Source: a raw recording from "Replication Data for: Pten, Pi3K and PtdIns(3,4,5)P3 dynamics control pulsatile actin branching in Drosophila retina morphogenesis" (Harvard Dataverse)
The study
The authors film living Drosophila retinas (pupal is inferred; exact age not recorded) by confocal microscopy. They compare wild-type eyes with eyes altered in Pten, Pi3K or Rac1/Rac2, using reporters of junctions, F-actin, myosin II, PIP3 and regulators. In general, each ommatidium shows four cone cells inside two primary pigment cells, surrounded by lattice cells and bristles.

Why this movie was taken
It is one of three wild-type recordings of GFP-tagged Rac1 listed beside three from pten3 mutant eyes, so it appears to be a control for that comparison. A single grey panel shows GFP-tagged Rac1, face-on. There are 85 frames about 60 s apart, 0 to 84.0 min; original scale 0.106 µm per pixel. No stimulus is recorded. The authors aligned in z, smoothed and projected each stack, so depth and fine detail are reduced. Contrast is fixed, with gamma 0.8. The eye is curved and the imaged slab thin: dark edges, a changing visible area and overall fading can reflect focus drift or bleaching, and sudden whole-field jumps are probably movement.

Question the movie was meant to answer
Where is tagged Rac1 in the wild-type retina, and does its level or distribution change over time?

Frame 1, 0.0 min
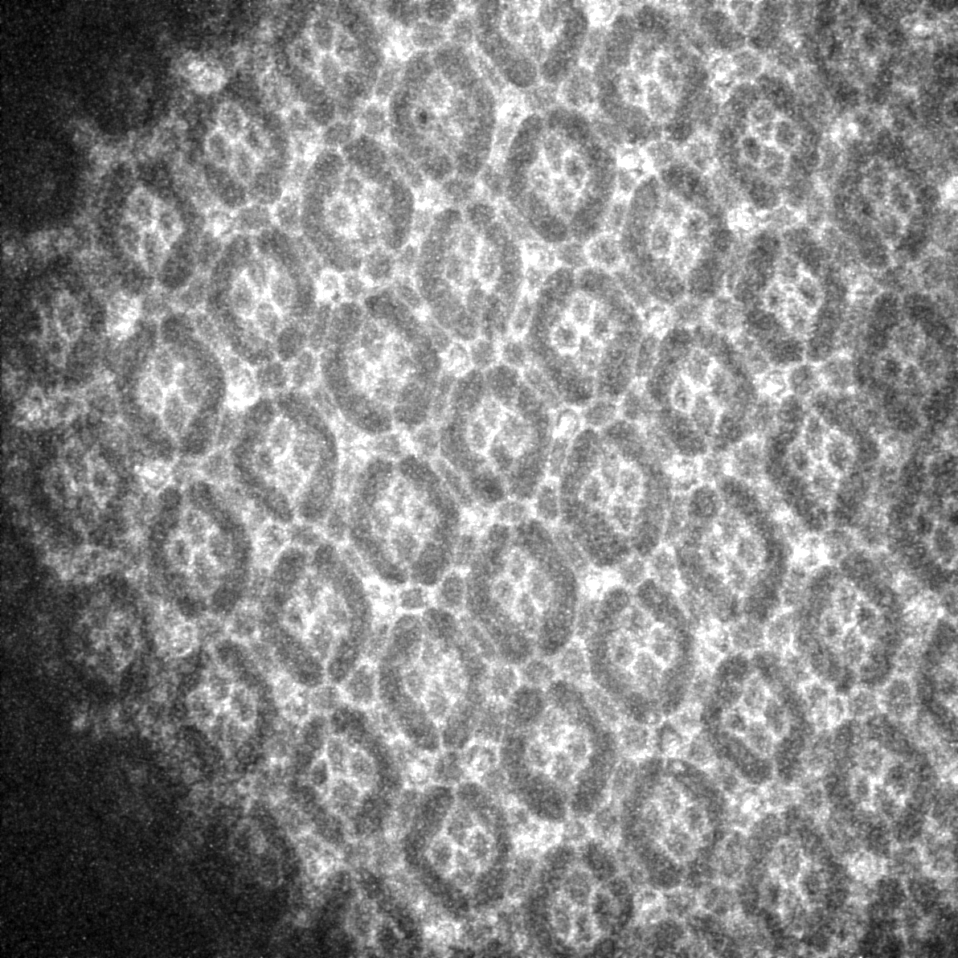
This pupal retina has already assembled its repeating ommatidia: in most units, two primary pigment cells enclose a cluster of four cone cells, and narrow lattice cells and bristle groups fill the space between neighbours. The primary cells meet in pairs around each cluster and the lattice is mostly a thin strip, so the main cell arrangement looks established.

Rac1 is a small GTPase that, in its GTP-bound form at membranes, drives branched actin assembly through SCAR/WAVE and Arp2/3. In many cells, PIP3 made by Pi3K recruits activators of Rac, and Pten opposes this by removing PIP3. In other work on this tissue, lattice cell contacts repeatedly shrink and expand as protrusive actin and contractile myosin alternate. The recording asks where Rac1 sits in normal eyes and whether its level fluctuates there.

Rac1-GFP is present in every cell type but unevenly: it is low and diffuse in the primary cells, higher along cone cell contacts and lattice cell borders, and strongest in compact foci at some lattice corners, probably bristle groups. The tag reports total Rac1, not its active form, and closely apposed membranes also concentrate signal. Cone clusters differ in sharpness, probably because the curved eye is sectioned at different depths.

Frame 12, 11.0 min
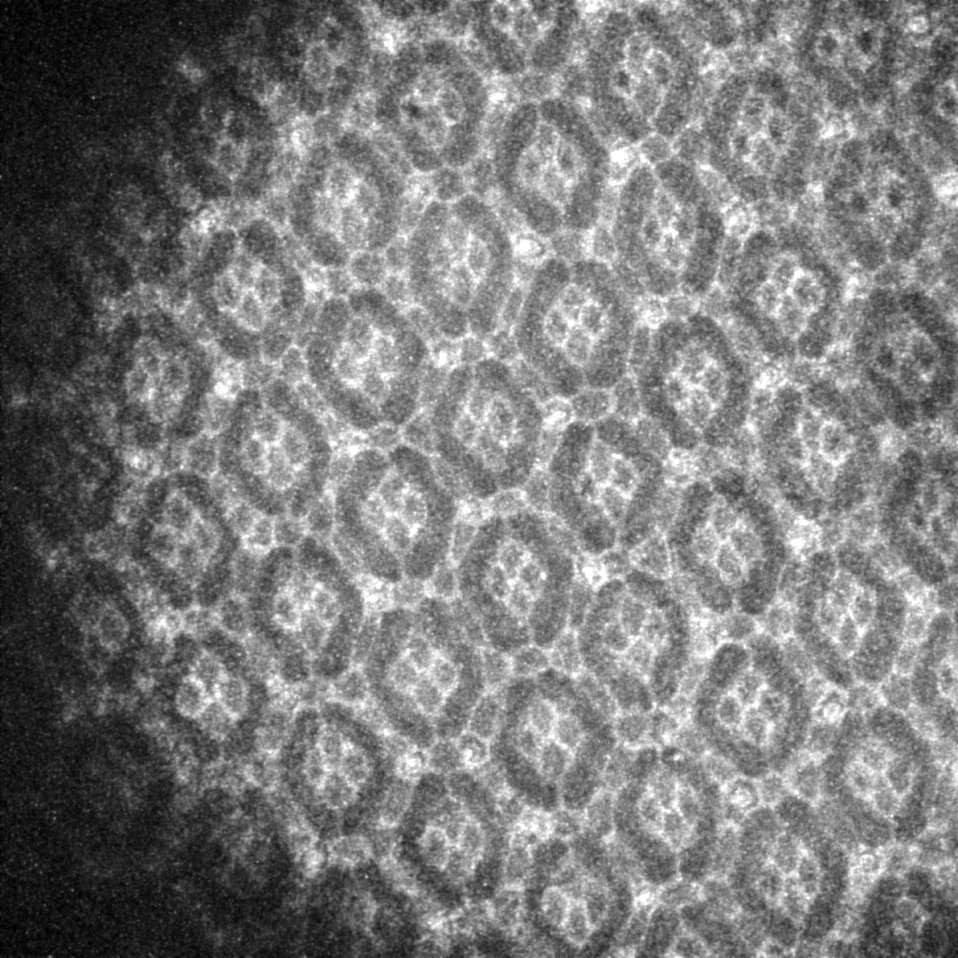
The retina holds its cell arrangement and its uneven Rac1 distribution over these 11 minutes. The same ommatidia keep four cone cells inside paired primary cells, and no cell visibly changes neighbours. Rac1-GFP remains low in primary cells, higher along cone and lattice borders, and strongest at scattered lattice corners. In other cells Rac exchanges between membrane and cytosol within seconds to minutes, so this stable pattern is probably actively maintained rather than static.

Several of the strongest foci now show as small rings around a compact centre, which fits one cell wrapped by others and strengthens the bristle-group reading.

Ommatidia at the eye's margin lose signal across all their cell types together, as expected if the curved edge is leaving the imaged slab, so this is not evidence of Rac1 loss. Cone borders sharpen in some units and blur in others, without a shared trend. Lattice contacts may be pulsing, but no coordinated Rac1 rise or fall stands out; total Rac1 could stay steady while its active fraction fluctuates.

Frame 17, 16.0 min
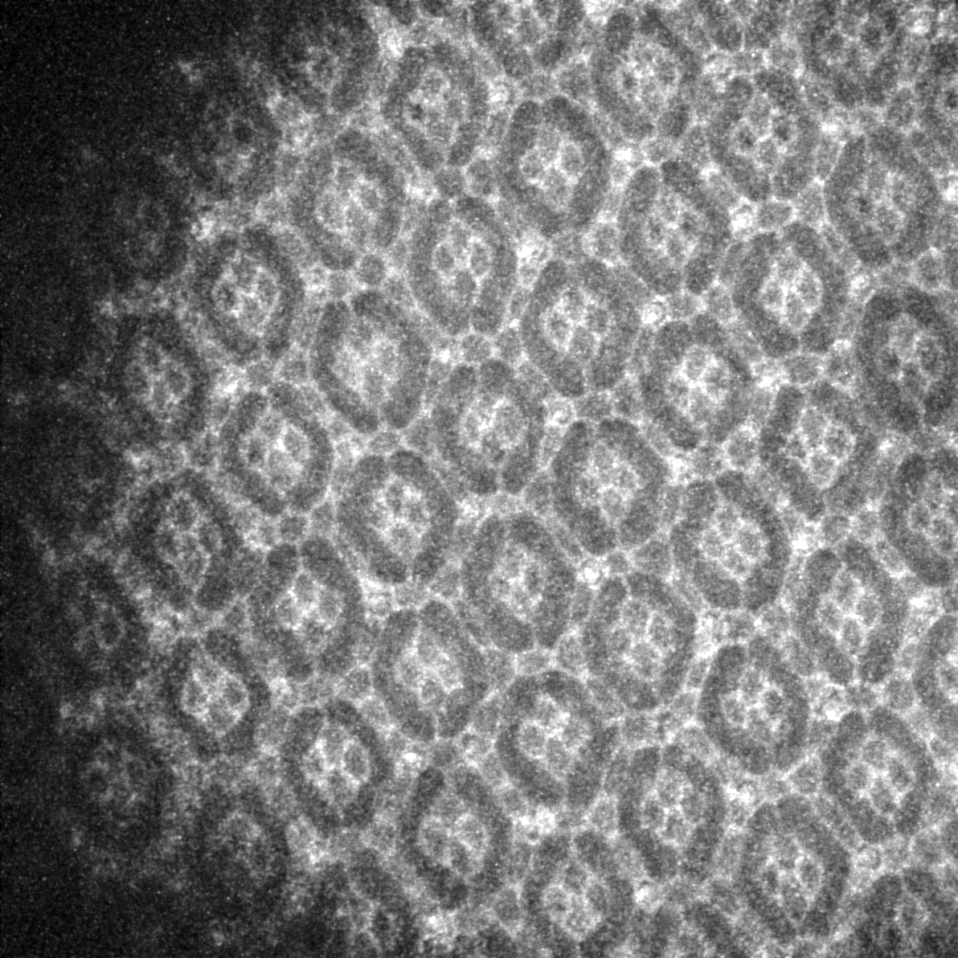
The wild-type retina keeps its architecture and its Rac1 distribution through this interval. Cone cells stay enclosed by their primary cell pairs, and Rac1-GFP remains low in primary cells, with higher signal at cone contacts and lattice corners. No cell type shows a sustained gain or loss of Rac1.

Cone contacts in individual ommatidia turn crisp or grainy from one minute to the next, out of step with their neighbours. Small depth shifts probably explain this better than Rac1 moving on and off membranes, although local exchange cannot be excluded. Along the curved margin, some ommatidia come into view while others fade, which further supports changing focus over Rac1 loss.

The ring-like bristle foci also come and go within minutes, so their appearance by 11 min probably reflected the depth sampled rather than new assembly. If Rac1 drives pulses of actin at lattice contacts here, they must be too local or brief to stand out in total Rac1.

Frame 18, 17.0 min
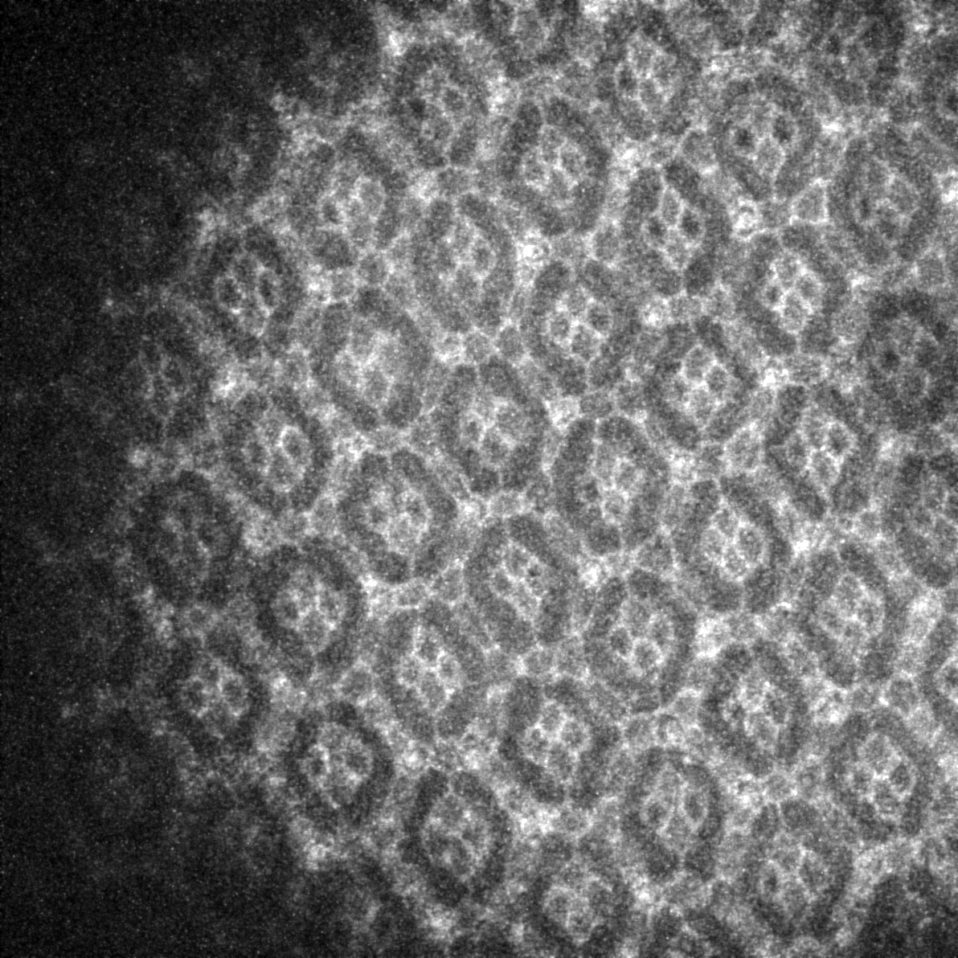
The retina's cells keep their positions, and there is no convincing sign that they redistribute Rac1 in this minute. What changes is probably the level at which the curved epithelium is sampled. Ommatidia along the margin lose Rac1-GFP from cone, primary and lattice cells alike, while many farther in show crisper cone contacts around darker cell interiors. Unlike the out-of-step changes before, this shift is shared across neighbours and graded from margin to interior. One-minute membrane recruitment is possible in principle, but would not readily explain all cell types dimming together at the edge.

The sharper sections do clarify where Rac1 sits: cone cells hold more of it along their shared contacts than in their interiors, consistent with a membrane-associated GTPase, though two apposed membranes add to that contrast. Primary cells remain low and lattice corners high, so the differences between cell types survive the depth change.

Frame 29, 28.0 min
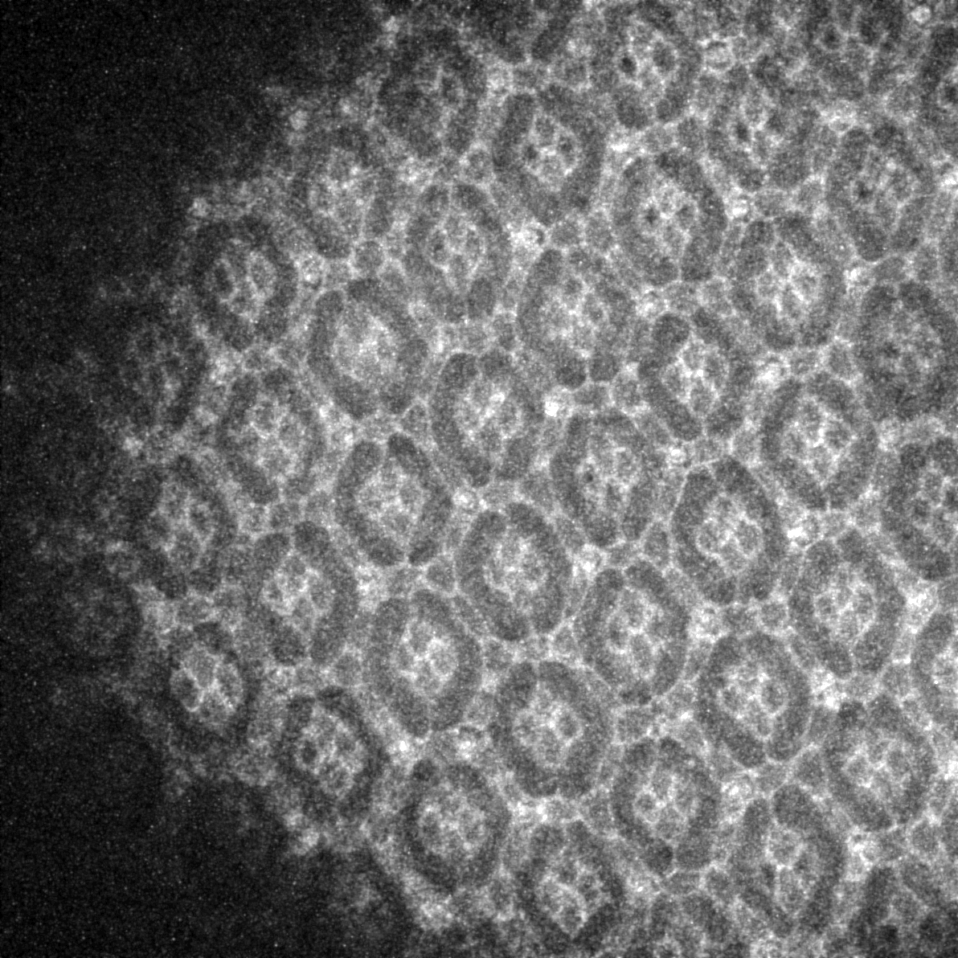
The retina keeps its cell arrangement over these 11 minutes, and each cell type keeps its relative share of Rac1. Cone cells remain in fours within paired primary cells, no neighbour exchange is visible, and the whole epithelium shifts only slightly as a sheet.

From about 22 to 24 min onward, the change that came abruptly at 17 min is slowly undone. Dark cone interiors fill back in, approaching their brightness before 17 min, and cone contacts look grainier. Lattice cells again stand out as thin Rac1-GFP outlines, much as they did before 17 min, with clear notches where the two primary cells meet. Because the cell types change together and return towards an earlier state, a slow drift of the sampled depth explains this better than Rac1 moving onto lattice membranes, although this movie alone cannot exclude some redistribution. Interior Rac1-GFP does not fall from 17 to 28 min, so bleaching is slow here unless drift hides it.

The outlines suggest that lattice cells, like cone cells, hold Rac1 along their contacts, where it could support local actin assembly. They do not show that this Rac1 is active, and no lattice contact can be followed confidently through a pulse.

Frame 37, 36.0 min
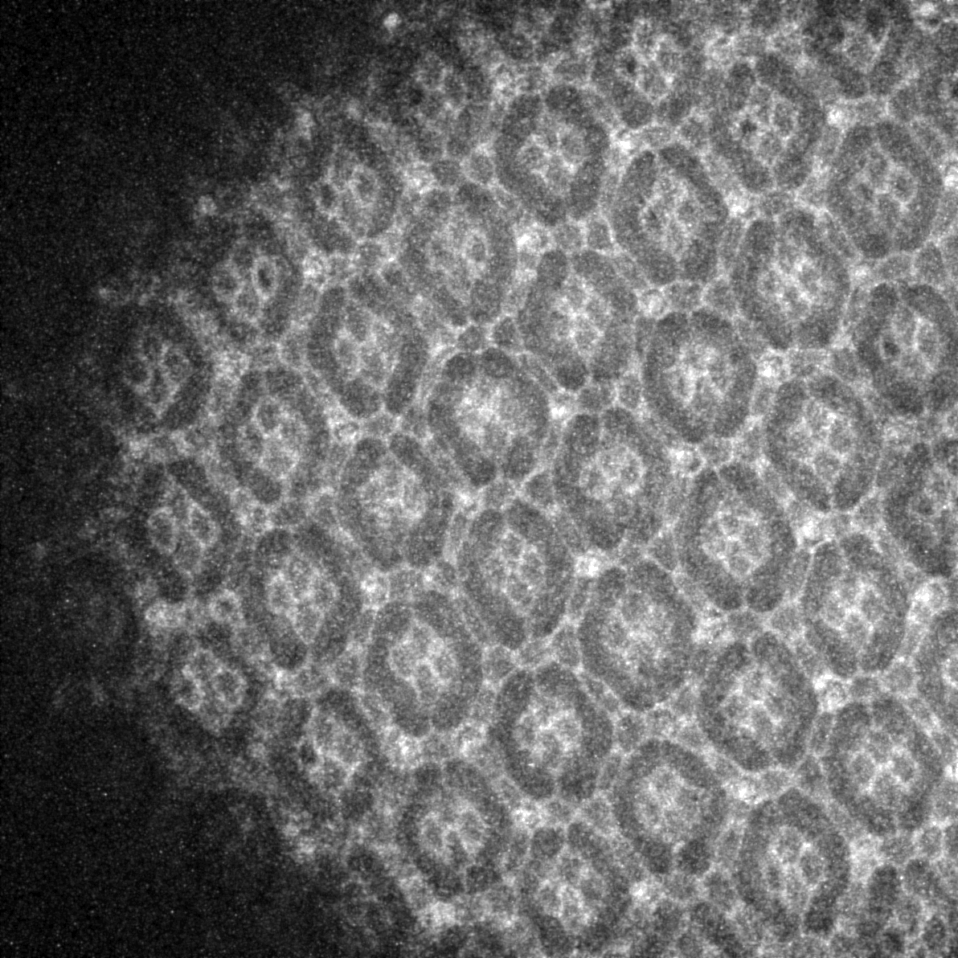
The retina keeps its cell arrangement and its ranking of Rac1 between cell types over these 8 minutes. Each ommatidium I can follow retains its cone cells inside the same primary pair, and the sheet shifts collectively by only a few per cent of the spacing between ommatidia, so nothing suggests rearrangement.

The lattice cells stay well outlined, many showing two thin Rac1-GFP borders flanking a greyer interior. That interior is still brighter than the neighbouring primary cells, so lattice cells probably carry more Rac1 in their cytoplasm as well as along their contacts, although a blurred projection could spill border signal inward.

Several primary pairs look broader or rounder while the cone contacts they enclose turn grainy and cone interiors stay filled in. Primary cell expansion is conceivable, but the simultaneous cone blurring and unequal changes along the margin favour a different sampled depth. Interior Rac1-GFP again holds almost level. Bristle foci still alternate between compact and ring-like, and no lattice contact shows a Rac1 rise that clearly outlasts this flicker.

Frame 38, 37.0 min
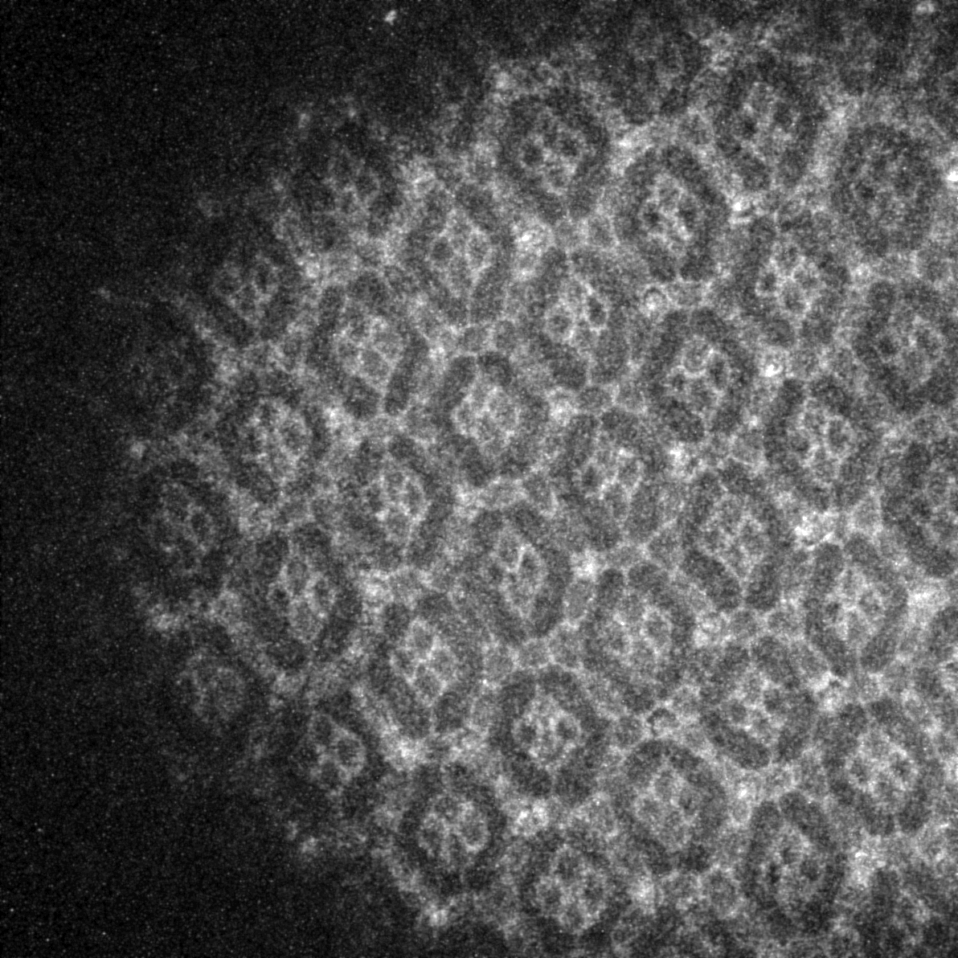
The retina keeps its cells in place, and this one-minute change is too broad to read as Rac1 moving within cells. Ommatidia along the margin lose about half their Rac1-GFP, from cone, primary and lattice cells together, while interior ommatidia lose about a fifth. Farther in, many cone clusters gain crisp contacts around dark interiors, while lattice cells lose much of the paired thin outline they showed at 36 min and become hazy bands. This closely repeats the 17 min shift, so the curved epithelium has probably been sampled at a different depth again, nearer its apical surface.

The reversal helps with two earlier uncertainties. Lattice outlines that were regained over minutes soften in one, which favours depth over gradual Rac1 recruitment to lattice membranes. Several primary pairs also look narrower again, so their apparent broadening was probably not growth.

Across both depths, primary cells stay lowest and lattice corners strongest, so that ranking probably reflects real differences in Rac1 between cell types. Corner foci also lose least, about an eighth, as expected if bristle cells reach above their neighbours. Pulses at individual lattice contacts cannot be judged across this shift.

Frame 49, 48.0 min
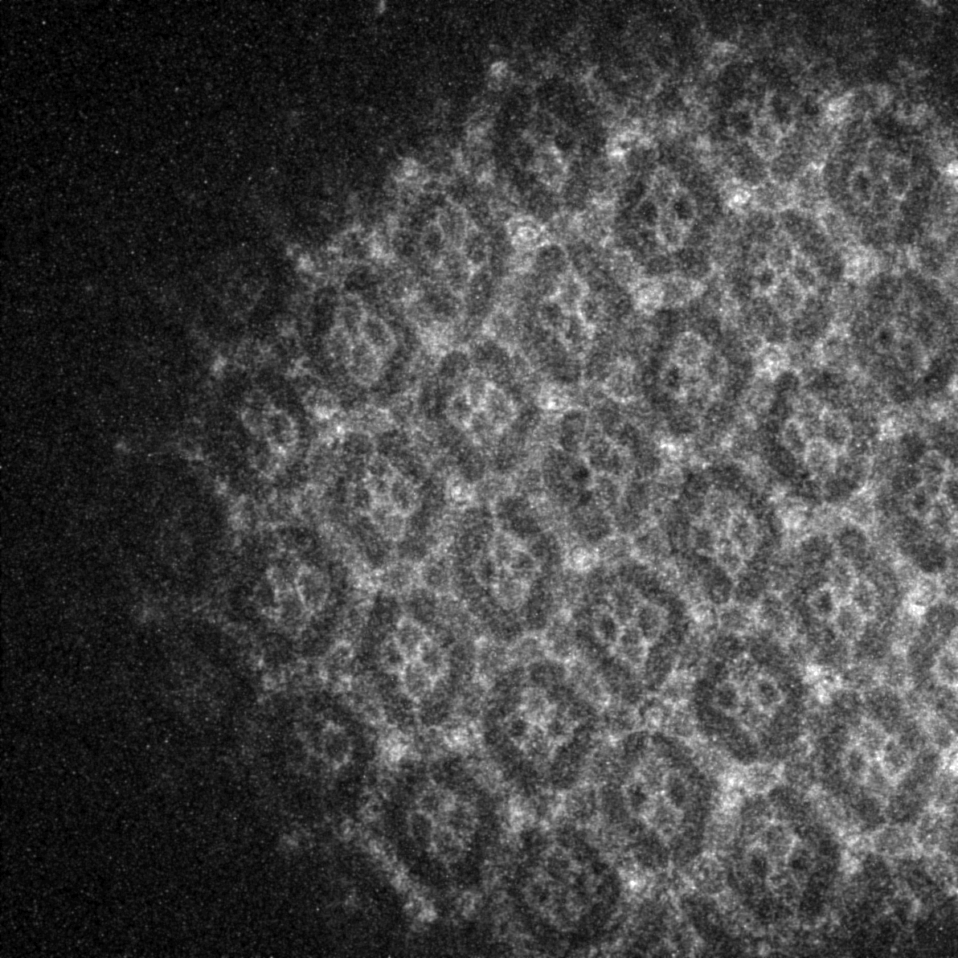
The retina keeps its cell arrangement over these 11 minutes, and each cell type keeps its place in the Rac1 ranking. I can follow the interior ommatidia through a small, mostly collective shift without any exchange of neighbours. Rac1-GFP stays lowest in primary cells, intermediate along cone contacts and the lattice, and strongest at lattice corners.

Total signal falls in all cell types, by about a fifth in the interior and more at the curved margin, where several ommatidia have almost vanished by 48 min. A fall shared by all cells fits a changing depth plus some bleaching better than Rac1 degradation, so it should not be read as declining Rac1.

Lattice cells become harder to tell apart, merging into hazier bands. Single cone interiors flicker from minute to minute, but the pattern beneath that flicker lasts: in nearly every interior cluster the same one of the four cone cells is darkest, one of the two flanking cells that face the middle of a primary cell. The opposite flanking cell is next, and the two cells at the seams between primaries stay brighter. So regular a pattern points to cell shape or contents at the level now sampled, such as an organelle that excludes Rac1, possibly exaggerated by tissue tilt. Brief activity pulses at single contacts remain possible, but total Rac1 does not reveal them.

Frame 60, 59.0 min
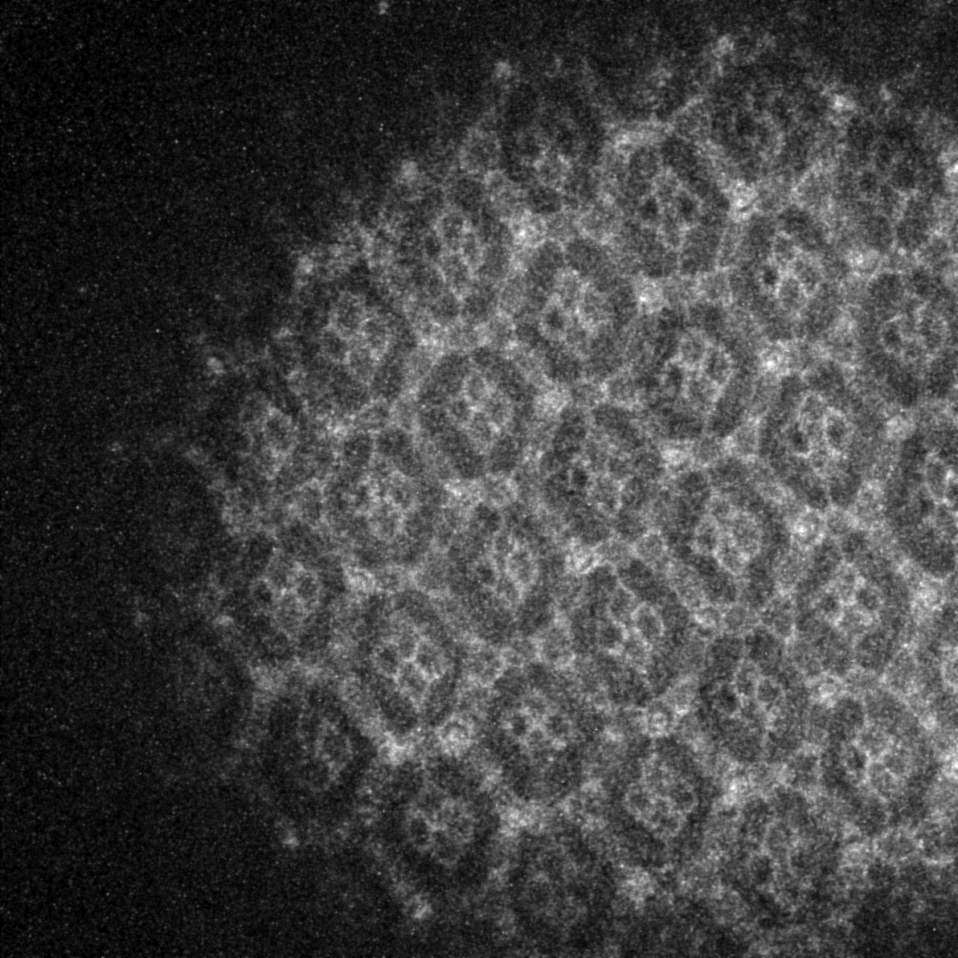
The retina keeps its cell arrangement over these 11 minutes, and its cell types keep their order of Rac1 abundance. Interior ommatidia retain four cone cells within the same primary pair, with no neighbour exchange that I can follow.

Interior Rac1-GFP now holds almost level, after falling by about a fifth over the previous 11 minutes. Bleaching should continue at a similar rate in both intervals, so most of the earlier fall was probably a change of depth, unless drift hides bleaching here. Ommatidia near the upper margin still dim in all cell types, which fits the edge of the dome leaving the slab.

Lattice cells stay hazy. A few borders and the seams between paired primary cells can be picked out in single frames, but the outlined lattice and filled-in cone interiors seen before 37 min do not return together, so there is no sign of renewed Rac1 recruitment to lattice contacts or of primary cell growth. In almost every interior cluster the same flanking cone cell remains the darkest. Its depth flickers from minute to minute, out of step between ommatidia, but the difference between the cone cells persists, so I see a stable pattern and no new redistribution.

